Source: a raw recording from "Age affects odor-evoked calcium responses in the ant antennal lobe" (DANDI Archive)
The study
The authors image odour-evoked calcium signals in the antennal lobe of living clonal raider ants (Ooceraea biroi) and ask whether odour coding differs between workers about two weeks old (nurse-like) and about two months old (forager-like). Ants received five general odorants, two alarm pheromones or paraffin oil solvent; odours were at 3% or 48%.

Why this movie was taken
It is one of many recordings in that collection, not chosen for what it shows. A 60-day-old worker (line B, ie1-DsRed, ObirOrco-QF2, 15xQUAS-GCaMP6s) is given 48% 4-methyl-3-heptanol, an alarm pheromone, triggered from 2.4 to 7.4 s. GCaMP6s reports calcium in Orco-positive olfactory sensory axons in the glomeruli. Right lobe; up is lateral, right is anterior. Top row: mean of 4 planes 25-70 µm deep; bottom row: mean of 4 planes 85-130 µm deep. Left: fluorescence. Right: dF/F against the first 3 volumes (dark grey none, brighter a rise, black a fall). 40 volumes, 1.21 s apart, 0-47.18 s; 0.385 µm per pixel. Only 8 of 33 planes are used, so some glomeruli are missed. Planes are aligned in x and y only; depth shifts can cause flicker or mottling, and bleaching is uncorrected.

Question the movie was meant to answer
Does calcium in the glomeruli change around the odour pulse and, if so, where, when and for how long?

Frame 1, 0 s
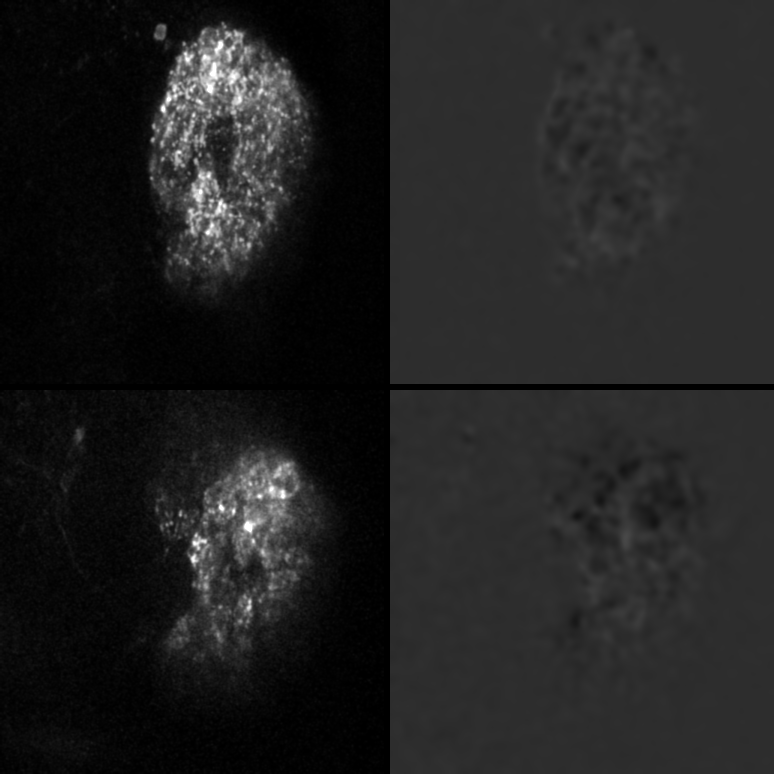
The antennal lobe is the ant's first olfactory relay, and it is resting here before the odour arrives. Each olfactory sensory neuron in the antenna typically makes one odorant receptor that works with the co-receptor Orco. Neurons sharing a receptor are thought to send their axons to the same glomerulus, where they synapse onto projection neurons and local interneurons. Only the Orco-positive sensory axons carry GCaMP6s, so the movie reports the lobe's input, not its output.

Axon terminals pack the shallow planes as a dense, finely punctate oval around a dim core, probably neuropil or tracts poor in labelled axons. Deeper, they form coarser, more separate clumps, including a small group set apart posteriorly. This resting fluorescence reflects axon density and sensor level as well as calcium, so a bright glomerulus need not be an active one.

The dF/F maps show only weak mottling, somewhat darker in the deep anterolateral lobe, with no glomerulus-shaped rise. This volume is itself part of the baseline, so slight movement in depth or noise explains that better than inhibition. The pulse of 4-methyl-3-heptanol will test which axons respond. Earlier work in this species found that alarm pheromones activate few glomeruli, so a response could be very local.

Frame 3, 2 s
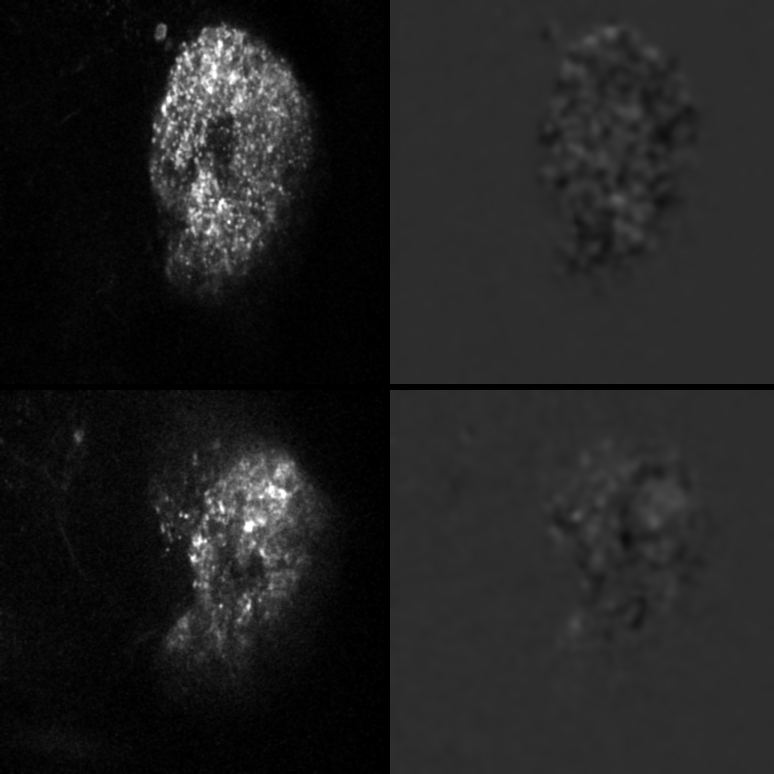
The sensory axons still show no clear odour response. This volume falls almost exactly at the odour trigger, and the vapour must still travel to the antenna, cross the cuticle pores and open receptor-Orco channels before calcium can rise in the terminals.

In the deep anterolateral lobe, a rounded patch of axons that read slightly low at the start now reads slightly high, with a darker rim. It could be the first hint of a glomerular response, but tissue movement in depth is more likely. The small posterior axon group shows a different set of puncta, some further lateral, and the shallow axons show fine, mixed rises and falls. A shift in depth would change which terminals are sampled in this way, whereas calcium entry should brighten a glomerulus in place.

All three volumes so far form the baseline, so opposite deviations early and late are expected. Any real rise included here would make later responses look smaller. The patch needs to grow and persist to count as odour-evoked.

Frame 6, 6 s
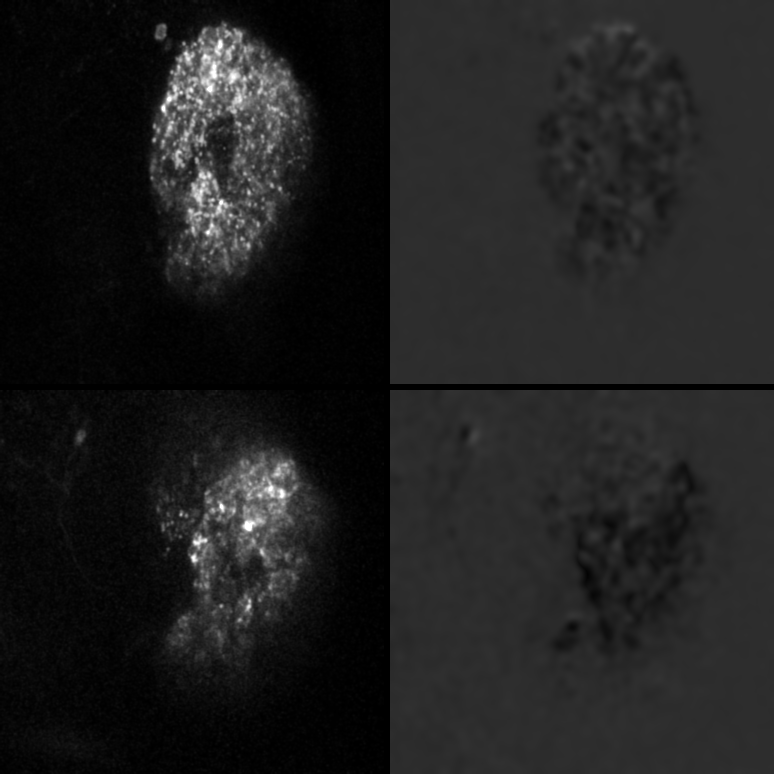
The sensory axons show no clear calcium rise about 3.6 s after the trigger, with the valve still open. It is early to judge: in two other ants of this collection given the same odour, the responding glomeruli are only starting to brighten about now. The responding glomeruli here may be just as slow, may lie outside the sampled planes or may respond weakly.

The deep anterolateral patch did not grow: it persisted at about 4 s, weakened by 5 s and is now gone, which weakens the idea that it was a first odour response. A small spot on the deep anteromedial margin also read about 15% high near 4 s, but so did many terminals around the deep lobe, and it has fallen back with them.

Instead, much of the deep lobe dims abruptly in this last volume, most strongly along its anterior and posterior flanks and in the posteromedial axon cluster, while the shallow axons dim only slightly. A labelled spot outside the lobe shows paired dark and bright edges, so the tissue has moved. Brain movement, perhaps partly in depth, explains this better than inhibition of axon terminals. The ant may have moved in reaction to the pheromone, but that is a guess. Such movement could also hide a small local response.

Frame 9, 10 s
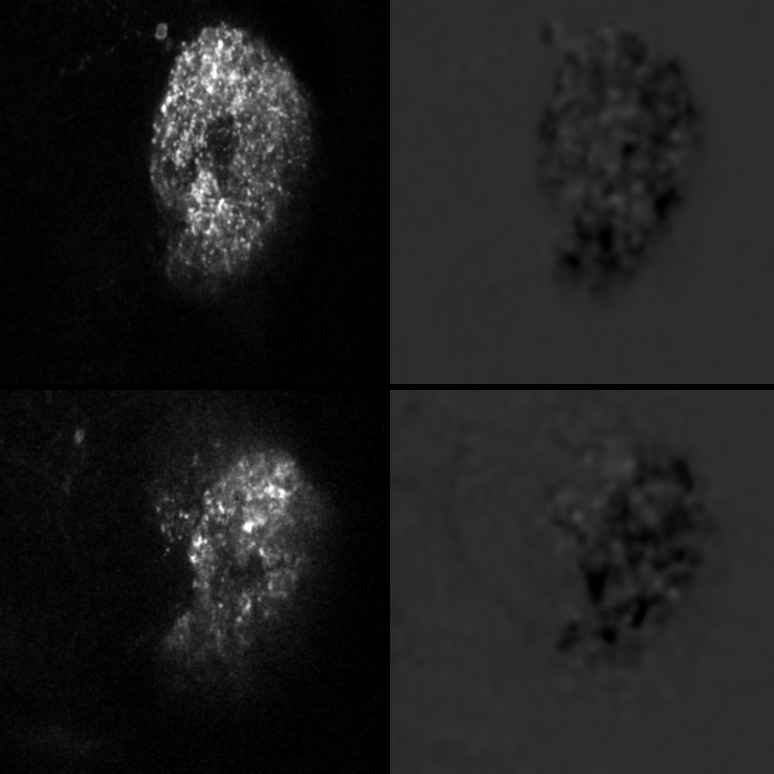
The sensory axons may now be giving their first odour response, on a very small scale. About 2.3 s after the pulse ended, a spot on the deep anteromedial margin has risen from slightly below baseline at 7 s to about 10% above it, while the axons around it read about 12% low. It is small and faint, so it needs to grow and persist, but a late onset is plausible because vapour may still be reaching the antenna. No whole glomerulus has brightened in these planes.

Elsewhere the dimming has persisted and reached the shallow axons. It appears across them at about 7 s, changes pattern at 8 s, and is now strongest at the medial end and anteromedial flank. Deep axons stay low medially and over much of the anterior lobe, while those at the posterolateral margin read slightly high.

A persisting shift in depth explains the broad losses best: a thin labelled process fades from the deep planes, leaving a dark line in dF/F, as a string of puncta appears beside the shallow lobe. Bleaching may add to the loss. In flies, GABA receptors on sensory terminals can sharpen and suppress their output (PMC4994068), but these patchy, shifting losses do not show whether that happens here.

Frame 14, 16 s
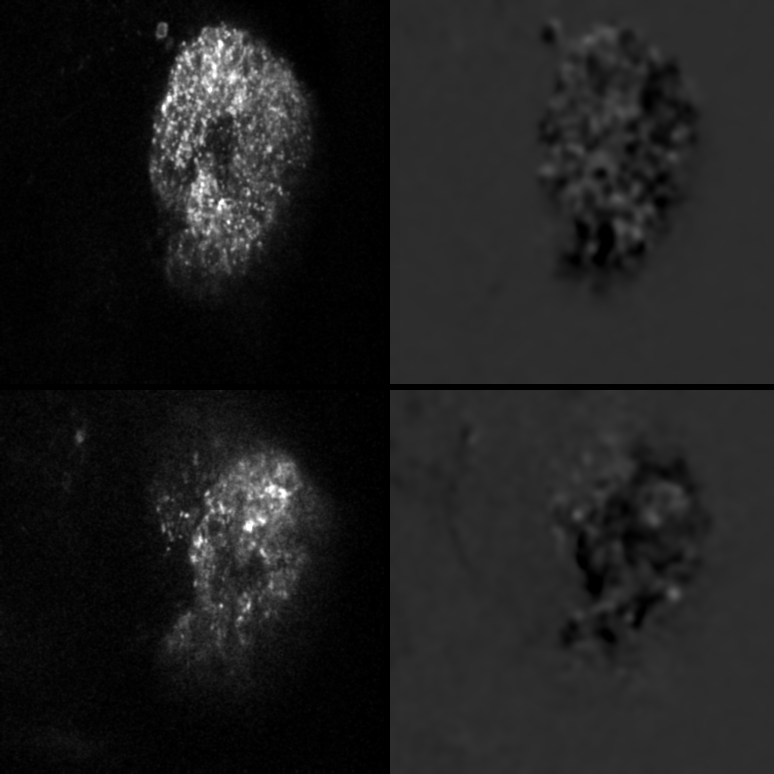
The sensory axons now show the movie's best candidate for an odour response: a spot about 3 µm across on the deep anteromedial margin. It jumps to about 28% above baseline at 11 s and climbs to about 43% at 16 s, although surrounding axons stay 5–11% below. Calcium that keeps rising after the valve closes could reflect odour lingering on the antenna. In another recording of this ant with the same odour, axons at the same place brighten strongly after the pulse, within a rounded glomerulus-like cluster about 11 µm across. The spot may therefore be a few terminals at the edge of one responding glomerulus. A dark bar just posteromedial to it shows that tissue is also shifting, so the size of the response is uncertain.

The rounded anterolateral patch is a weaker candidate. It stands out again within a dark rim at about 11 s, but mainly because the rim is dark: the patch itself is only 1–3% above baseline, and it read higher at the trigger, before odour could act.

Among shallow axons, the broad dimming has broken into fine, mixed rises and falls, with losses concentrated medially and along the anterior flank. The puncta beside the lobe fade again by 16 s, while the deep posterior margin darkens further. Continuing small depth changes explain these opposing signs best; bleaching probably adds to the losses.

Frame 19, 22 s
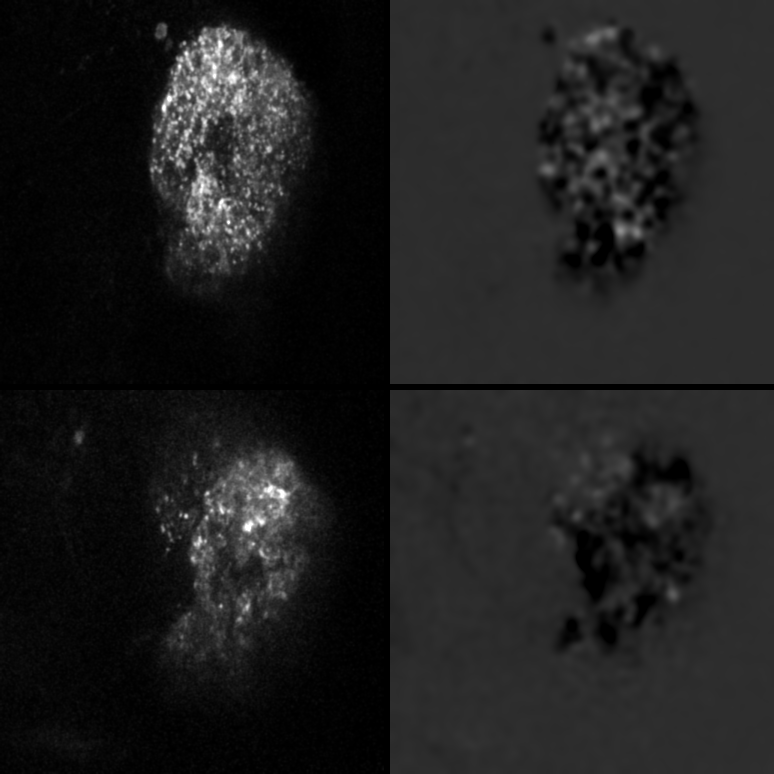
The sensory axons at the deep anteromedial margin hold the candidate response. The spot reached its highest level, about 47% above baseline, at 17 s and is still about 36% up at 22 s, some 14 s after the pulse ended, while its surroundings stay 7–14% low. Such a long plateau fits this collection: in other recordings, glomeruli that plainly respond stay bright for 20 s or more. Slow odour clearance may sustain the calcium, though receptor or terminal physiology could contribute.

The rest of the lobe changes differently, deepening a pattern that was already there. In the deep planes, the dark band along the lateral rim and the losses along the posterior and medial margins strengthen while keeping their places. The posterolateral axons and the anterolateral patch fluctuate up to about 10% above baseline, together, and both dip at 22 s. Shallow axons develop stronger fine-grained gains and losses, including a bright strip at the lateral tip that has been growing since about 10 s.

These wider losses and gains growing side by side suggest a slow depth drift away from the baseline position, probably with some bleaching. Lateral inhibition is a weaker explanation for the losses, since it would need to keep strengthening long after the odour stopped. Drift could also alter the spot, so calcium is the likely cause there rather than a proven one.

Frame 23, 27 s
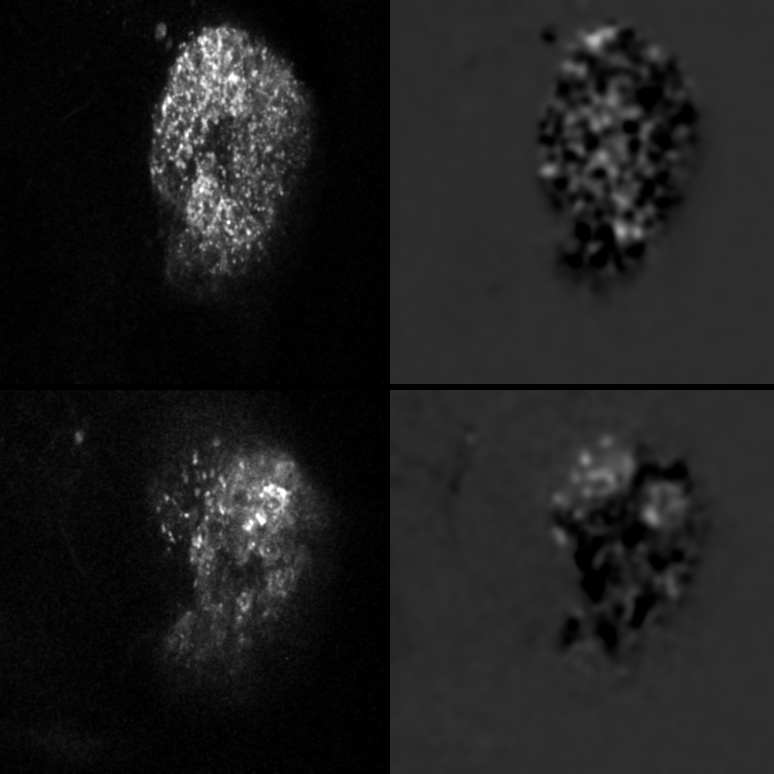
The sensory axons at the deep anteromedial margin lose most of their gain: the spot stays about 30% above baseline to 24 s, then falls to about 11% by 27 s, some 19 s after the pulse ended. Falling calcium could explain this, but the spot also stretches into a strip pointing laterally, so different terminals are probably being sampled and the decay time is uncertain.

Meanwhile the posterolateral and anterolateral deep axons rise together, starting with a step between 22 and 23 s, to about 29% and 18% above baseline. Their late rise, while the candidate response wanes, is unlikely to be a direct odour response. Posterolaterally, the gain comes from discrete puncta appearing between the main lobe and the small posterior axon group, which suggests that different terminals are entering the sampled depths. In the anterolateral patch, terminals outline a ring with a bright dot at its centre, faint at 22 s and now clear. In bees, sensory axons keep mainly to a glomerulus's outer region (PMC4148592), so a new cross-section through one could look like this; the central dot could be an axon passing through.

Losses persist along the lateral rim and medially, while shallow axons keep their mixed pattern with somewhat stronger contrast. Continued depth drift fits these changes best.

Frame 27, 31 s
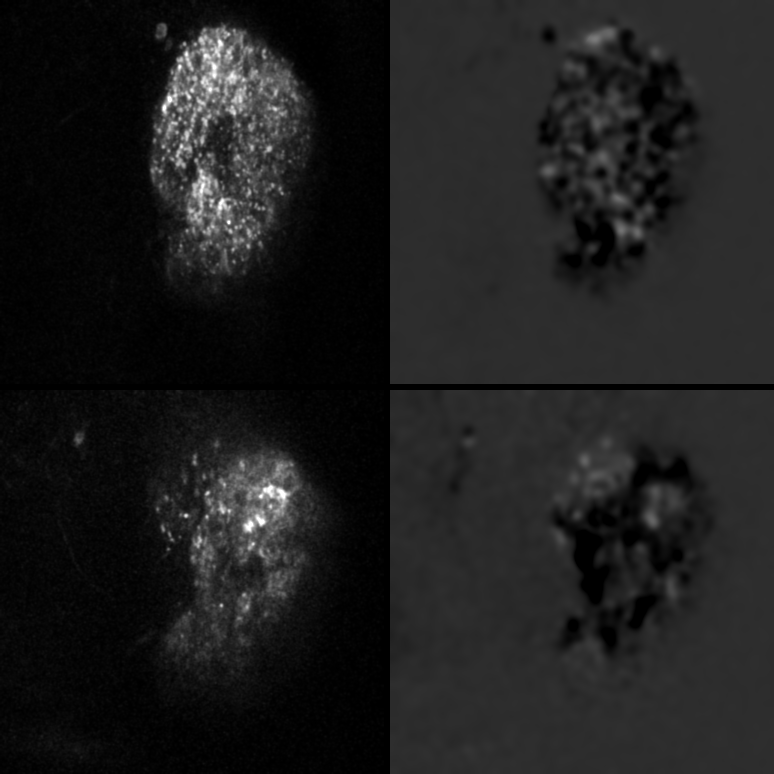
The sensory axons hold the same pattern until about 30 s, then change together in one step at 31 s, about 24 s after the pulse ended. Posterolateral puncta in the deep lobe lose more than half of their gain, from about 29% to 12%, and the anterolateral patch from about 15% to 8%, although its ring of terminals around a bright centre remains. In the same volume, the gains and losses among shallow axons become less contrasted, while the dark band along the deep lateral rim widens posteriorly. The deep anteromedial spot stays near the 10% it had fallen to and does not take part clearly.

Odour-evoked calcium would be expected to decay over several volumes in particular glomeruli, not drop at both depths at once. A sudden tissue movement partway back toward the baseline position fits better: the lobe, especially its shallow part, looks more like its starting image than it did a moment before. The labelled spot outside the lobe also has clear paired dark and bright edges, and a thin curved process posterior to the deep lobe becomes easier to see. Because the patch falls in step with distant puncta, a delayed calcium rise there becomes less likely. What moved the brain is unknown; muscle or gut activity is possible.

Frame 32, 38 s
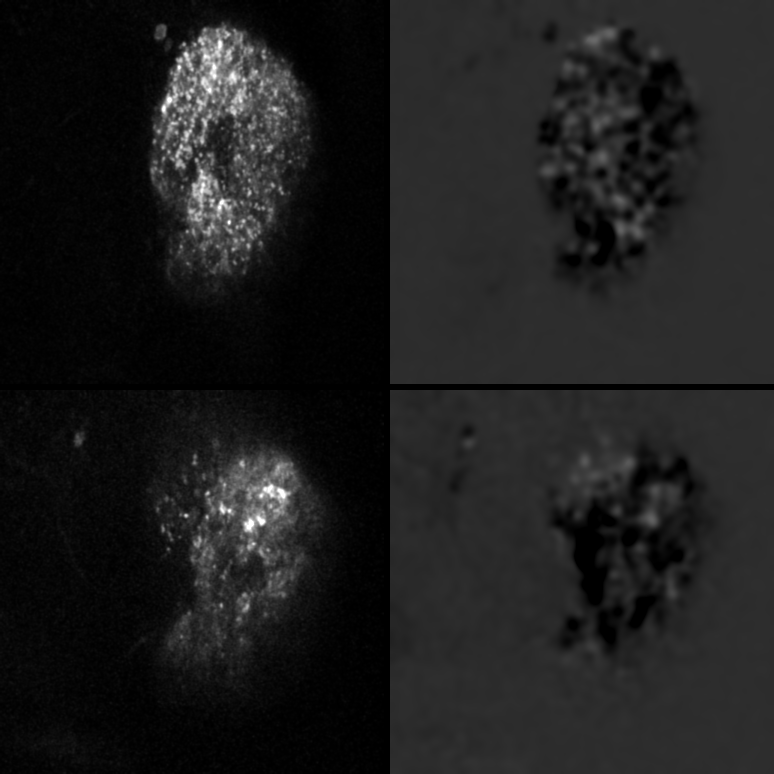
The sensory axons show no new odour response about 30 s after the pulse ended. In the deep lobe, the gains in the anterolateral patch and among the posterolateral puncta fade together, are weakest at about 35 s, then partly return by 38 s. The losses along the posterior and medial margins barely change, and the shallow axons keep nearly the same mixed pattern.

Two separate axon groups fading and recovering in step, with the same terminals reappearing in the same places, suggests that tissue moved slightly out of the sampled depths and back. Renewed calcium entry in both groups is possible, but there is no second pulse to drive it. The near-constant shallow pattern suggests that this shift mainly affected deeper tissue, unlike the step at 31 s that involved both depths.

The persistent losses fit a lasting offset from the baseline position, probably with bleaching, better than inhibition of axon terminals.

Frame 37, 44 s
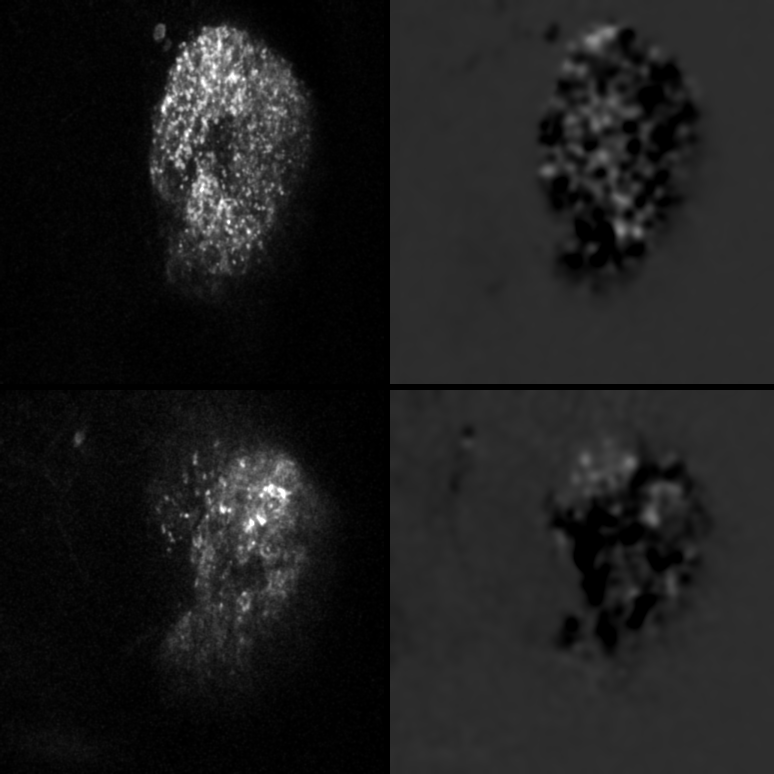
The sensory axons show no new odour response about 36 s after the pulse ended; instead, the pattern already present fades and returns at both depths. Gains in the deep anterolateral patch and posterolateral puncta weaken to a low at about 40–41 s, as the fine gains and losses among shallow axons lose contrast. All then strengthen together by 44 s, in the same places, with the anterolateral patch again a partial ring in dF/F. The anteromedial spot that brightened after the pulse only wavers near baseline, between about 2% and 15% above it.

Gains and losses sharpening side by side, in widely separated axon groups, fit tissue moving back toward the baseline depth and away again better than synchronous excitation and inhibition. Unlike the dip at 35 s, this one clearly includes the shallow axons, so such shifts are not confined to deeper tissue. Two dips about 6 s apart could reflect slow muscle, gut or haemolymph pumping, but that is a guess, and two are too few to establish a rhythm.

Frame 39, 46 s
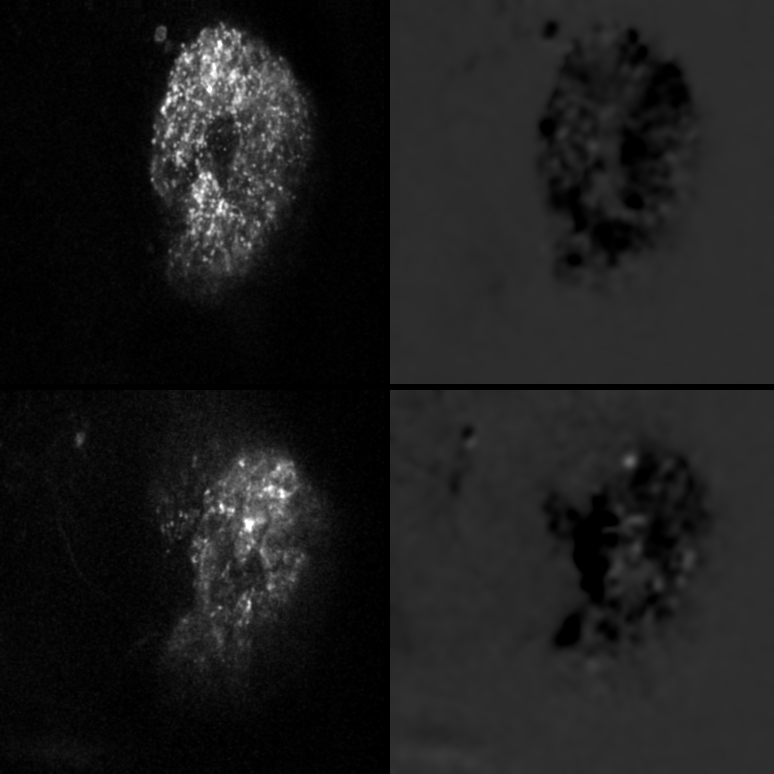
The sensory axons show no new response about 39 s after the pulse, and the deep anteromedial spot that brightened after the odour now reads about 9% below baseline. Shallow gains and losses begin to soften at 45 s, then at 46 s both depths change abruptly. The deep anterolateral ring and most posterolateral puncta lose their gain, while nearby losses along the lateral, anterior and medial margins also ease. A compact bright cluster stands out centrally among the deep axons, and the thin curved process posterior to them is easier to see again.

Gains and losses shrinking together suggest that the tissue moved partway back toward its baseline depth, rather than that calcium fell. The spot may have been shifted by the same step, so this volume cannot time the end of its response. The deep posterior margin stays dark, and shallow axons now read mostly below baseline, consistent with remaining misalignment plus bleaching.

This third fading, after those near 35 and 40–41 s, supports repeated internal movement but not a rhythm: the gaps are uneven, about 6 and then 5 s, and sampling every 1.2 s could disguise something faster. The ant may also have responded in glomeruli outside these planes.

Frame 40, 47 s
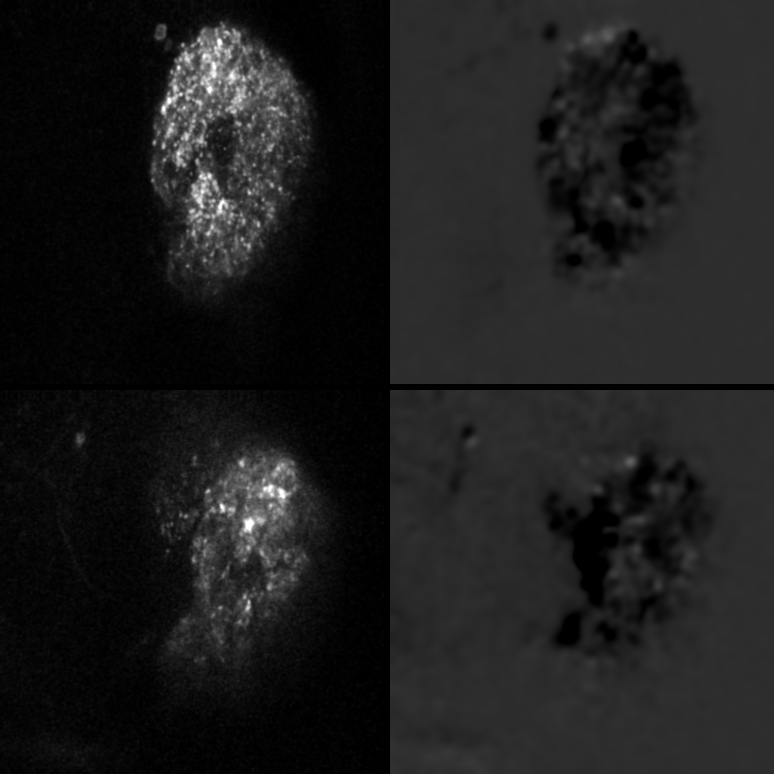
The sensory axons end the recording with no response in progress, about 40 s after the pulse. Most of the pattern left by the step at 46 s holds: the deep posterior margin stays dark, the central cluster stays bright and the anterolateral ring does not return. The anteromedial spot remains slightly below baseline.

The shallow axons change most. Their broad medial loss breaks into smaller patches, and a gain reappears at the lateral tip, where a strip has come and gone since the trigger. A faint gain also returns among the deep posterolateral puncta. Small gains recurring in separate places, long after the odour, fit slight tissue movement better than renewed calcium entry.

Across the movie, only that anteromedial spot brightened after the pulse, peaked and faded out of step with the drifting tissue. It is probably a weak, local odour response, because axons at the same place rose in another recording of this ant with the same odour, but movement leaves some doubt. One small spot fits earlier findings that alarm pheromones activate few glomeruli in this species. Other responding glomeruli may lie in the 25 unsampled planes.

